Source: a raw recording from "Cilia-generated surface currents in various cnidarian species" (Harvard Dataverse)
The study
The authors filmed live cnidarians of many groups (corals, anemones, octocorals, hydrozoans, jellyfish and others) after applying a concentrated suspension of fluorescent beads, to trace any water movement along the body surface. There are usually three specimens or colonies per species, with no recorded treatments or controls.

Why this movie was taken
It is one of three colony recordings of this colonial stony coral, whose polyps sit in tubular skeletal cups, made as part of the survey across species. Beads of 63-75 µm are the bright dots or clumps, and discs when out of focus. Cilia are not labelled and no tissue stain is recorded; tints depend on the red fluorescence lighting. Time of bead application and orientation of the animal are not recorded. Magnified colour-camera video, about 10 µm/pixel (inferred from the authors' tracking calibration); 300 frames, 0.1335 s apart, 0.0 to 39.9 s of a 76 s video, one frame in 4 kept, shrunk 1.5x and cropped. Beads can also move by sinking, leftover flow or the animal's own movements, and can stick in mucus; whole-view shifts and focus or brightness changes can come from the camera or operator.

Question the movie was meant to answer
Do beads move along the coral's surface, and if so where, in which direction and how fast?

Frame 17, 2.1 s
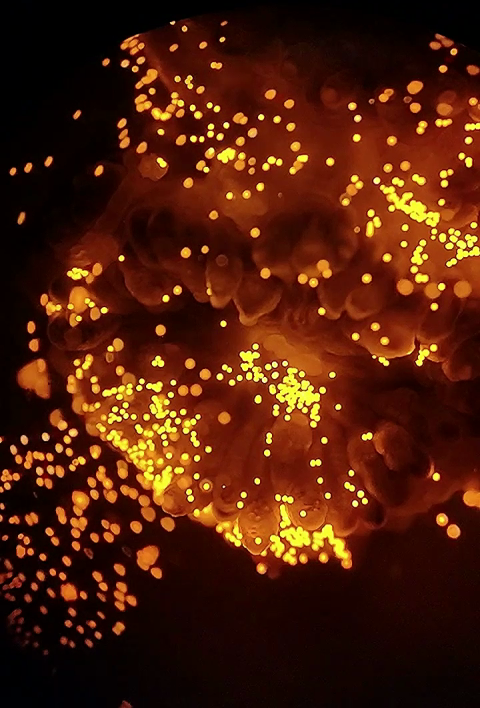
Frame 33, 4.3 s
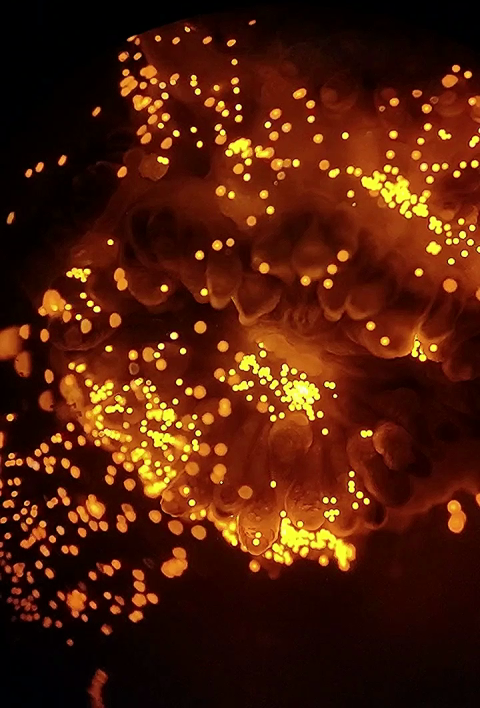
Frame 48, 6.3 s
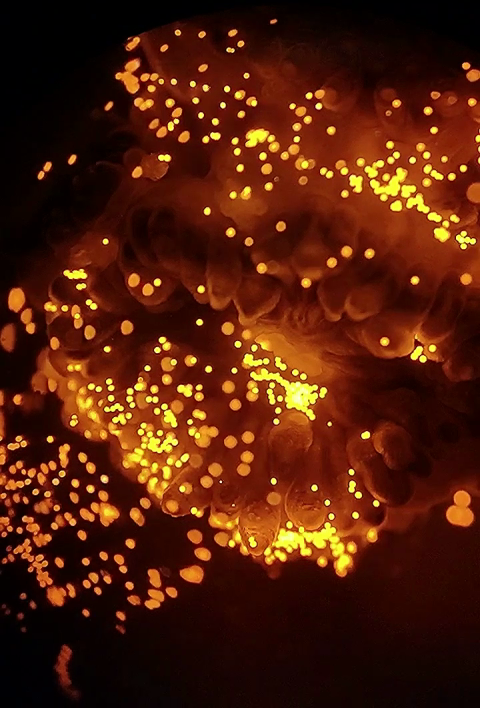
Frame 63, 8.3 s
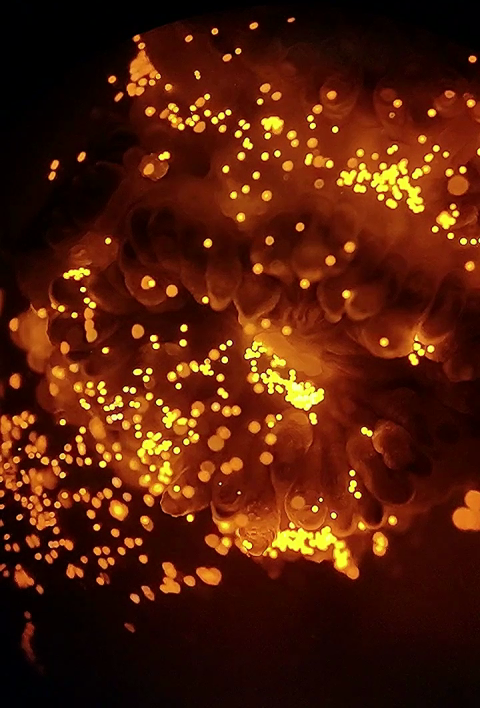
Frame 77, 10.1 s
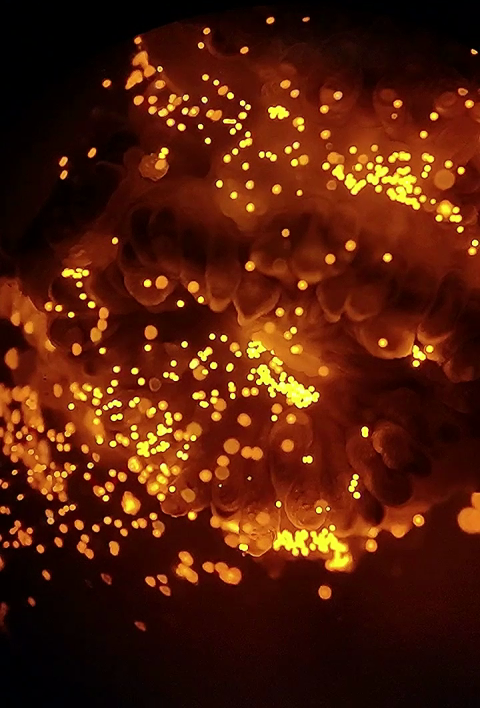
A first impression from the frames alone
Two opposed bead movements over the same tissue: beads drift in, turn short of the oral disc and go back out. Seen: many beads move off the lobe toward the central cluster in step with the off-colony water. Several then stop short, turn and travel outward in sharp focus, and some join the burst down the lower tentacles at about 22-25 s. The lobe outline barely changes. After the incoming supply runs out, the few remaining beads stay put or move outward. Inference: an outward near-tissue ciliary layer lies under inward-moving water, and beads change direction when they sink from one to the other, so no beat reversal is needed. If the coral itself draws the upper layer in, this would be a recirculating loop that samples particles above the polyp and rejects them along the tentacles. Known: ciliary vortices occur over other corals, but the background does not describe such a loop for this species.

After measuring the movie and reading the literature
Coral beads drift in, then turn back outward
In one coral recording, 62 bead tracks came in over a polyp, turned short of its centre and went back out, probably because they passed from drifting water into the coral's own outward surface current, although the cause was not tested.

The needed controls do not exist here: no depth measurement, arrested cilia or settled bath. What follows establishes movement, not cause.

The reader saw beads drift over a lobe of a Cladocora polyp, stop short of the oral disc and go back out. In this one movie that is real. Tracking gave 62 U-turns of at least 0.15 mm each way, 55 when the movie was linked backwards; 21 were free of close neighbours. Strips of 12 tracks show beads coming in and leaving along the lobe or down the lower tentacles.

Opposed movements coexist, and height appears to be part of the reason. Blurred beads crossed a ring round the centre 43 in and 2 out; sharp beads 27 in and 52 out. Blur improved prediction of direction beyond position (AUC 0.74 to 0.83), while time said little (0.55), so beat reversal is not needed. But the layer picture is incomplete. On the lobe itself sharp beads split 26 in and 23 out, and the outward majority comes from the lower tentacles, 29 of 30. Only 28 of 60 turning beads sharpened; 39 were already sharp, and the isolated beads' median did not change. Sharp neighbours oppose one another as often as blurred and sharp ones do. Turning was commoner in sharp beads, but with equal follow-up the difference is 31 of 40 against 8 of 15, p=0.10.

The proposed recirculating loop is not supported. The blurred stream leaves on the far side, and its supply dies away. I read it as leftover drift, and the lower outward current as probably ciliary, at about 60%. The main rival, at about 25%, is crossing between inward and outward tracts on the tissue.

U-turns were 6 of 36 inbound beads in colony 1 and 0 of 13 in colony 2, so the event is not clearly repeated. Sharp outward motion is strong in colony 1 (205 of 207 crossings) but one-sided in colony 2 (right 44 of 48, left 3 of 6).

The source paper, PMC13111671, already reports simultaneous inward and outward paths in large-polyp corals and turning beads in Fungia. Ambient flow over a ciliary layer is shown in Porites with arrested-cilia controls. What is left is a counted case in one colony, much of it probably set by how beads were delivered. The Fig. 7 caption calls Cladocora mainly mouth-directed; whether drift contributed could be asked by sorting the published tracks by focus, but these movies do not settle it.

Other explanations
1. Fixed surface domains, beads crossing from an inward to an outward tract at one height: about 25%, and likely to contribute. For: position alone gives AUC 0.74; sharp beads split 26/23 on the lobe; many turns without focus change. Against: blur adds information, and inward sharp beads decline with the bath supply (97 to 12). Not excluded.

2. Passive return eddy of bath flow round the polyp: about 7%. For: no arrested-cilia control. Against: outward runs persist after supply ends; colony 1 is radial in both halves.

3. Coral-driven recirculating loop: about 5%. Against: upper stream leaves on the far side. A weak loop under the drift is not excluded.

4. Beat reversal: about 2%. Against: both directions coexist; time alone AUC 0.55; turns spread over frames 30-210.

5. Tracking error for the phenomenon as a whole: about 1%; individual crowded tracks may be wrong (21 of 62 isolated, 55 in reversed linking).

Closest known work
Nearest: PMC13111671 (opened in part). Same dataset; inward and outward bead paths together, and turning beads in Fungia. Left as new: U-turns counted in Cladocora colony 3 and their partial relation to blur.

PMC7200650 (opened in part): Porites lutea; plane-parallel ambient flow over ciliary vortices of 200-500 um that are absent when cilia are suppressed. Same layering idea, with the control missing here; different species, no sinking beads.

PMC13319206 (opened in part): black corals; ciliary vortices, transport to the mouth, occasional ejection. Different group.

PMC12377810 (opened in part): Xenia; inflow balances an outward jet driven by pulsation, not cilia.

Lewis and Price, and Yonge, are cited in the source; not opened.

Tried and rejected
- Minimum-R Fisher test (p=0.02): biased by track length; replaced by blur at closest approach, p=0.10 or 0.013 depending on follow-up.
- Sharpening at the turn as a rule: 28 of 60; isolated subset median unchanged.
- Blurred-sharp neighbour pairs: no excess opposition.
- Uniform outward layer over the lobe: 26 in / 23 out.
- Coral-driven loop: upper stream is through-flow.
- Speed persistence: with one speed floor for all classes, moving blurred beads also keep about 0.12 mm/s; only their number falls (64 to 12).

Data handling: a single 2-D projection cannot give height; blur is unsigned and 'above' is assumed. It can make crossing layers look like one tissue, and steep tissue shortens paths, but cannot alone make one followed bead reverse. The excerpt is the first 40 of 76 s, 1 frame in 4 and shrunk 1.5x; motion is about 1-2 px per frame, so sampling does not create reversals except by swaps in crowds. No averaging. Blur in crowds is inflated by neighbours; the centre was set by eye (shifts of 20 px do not change the result).

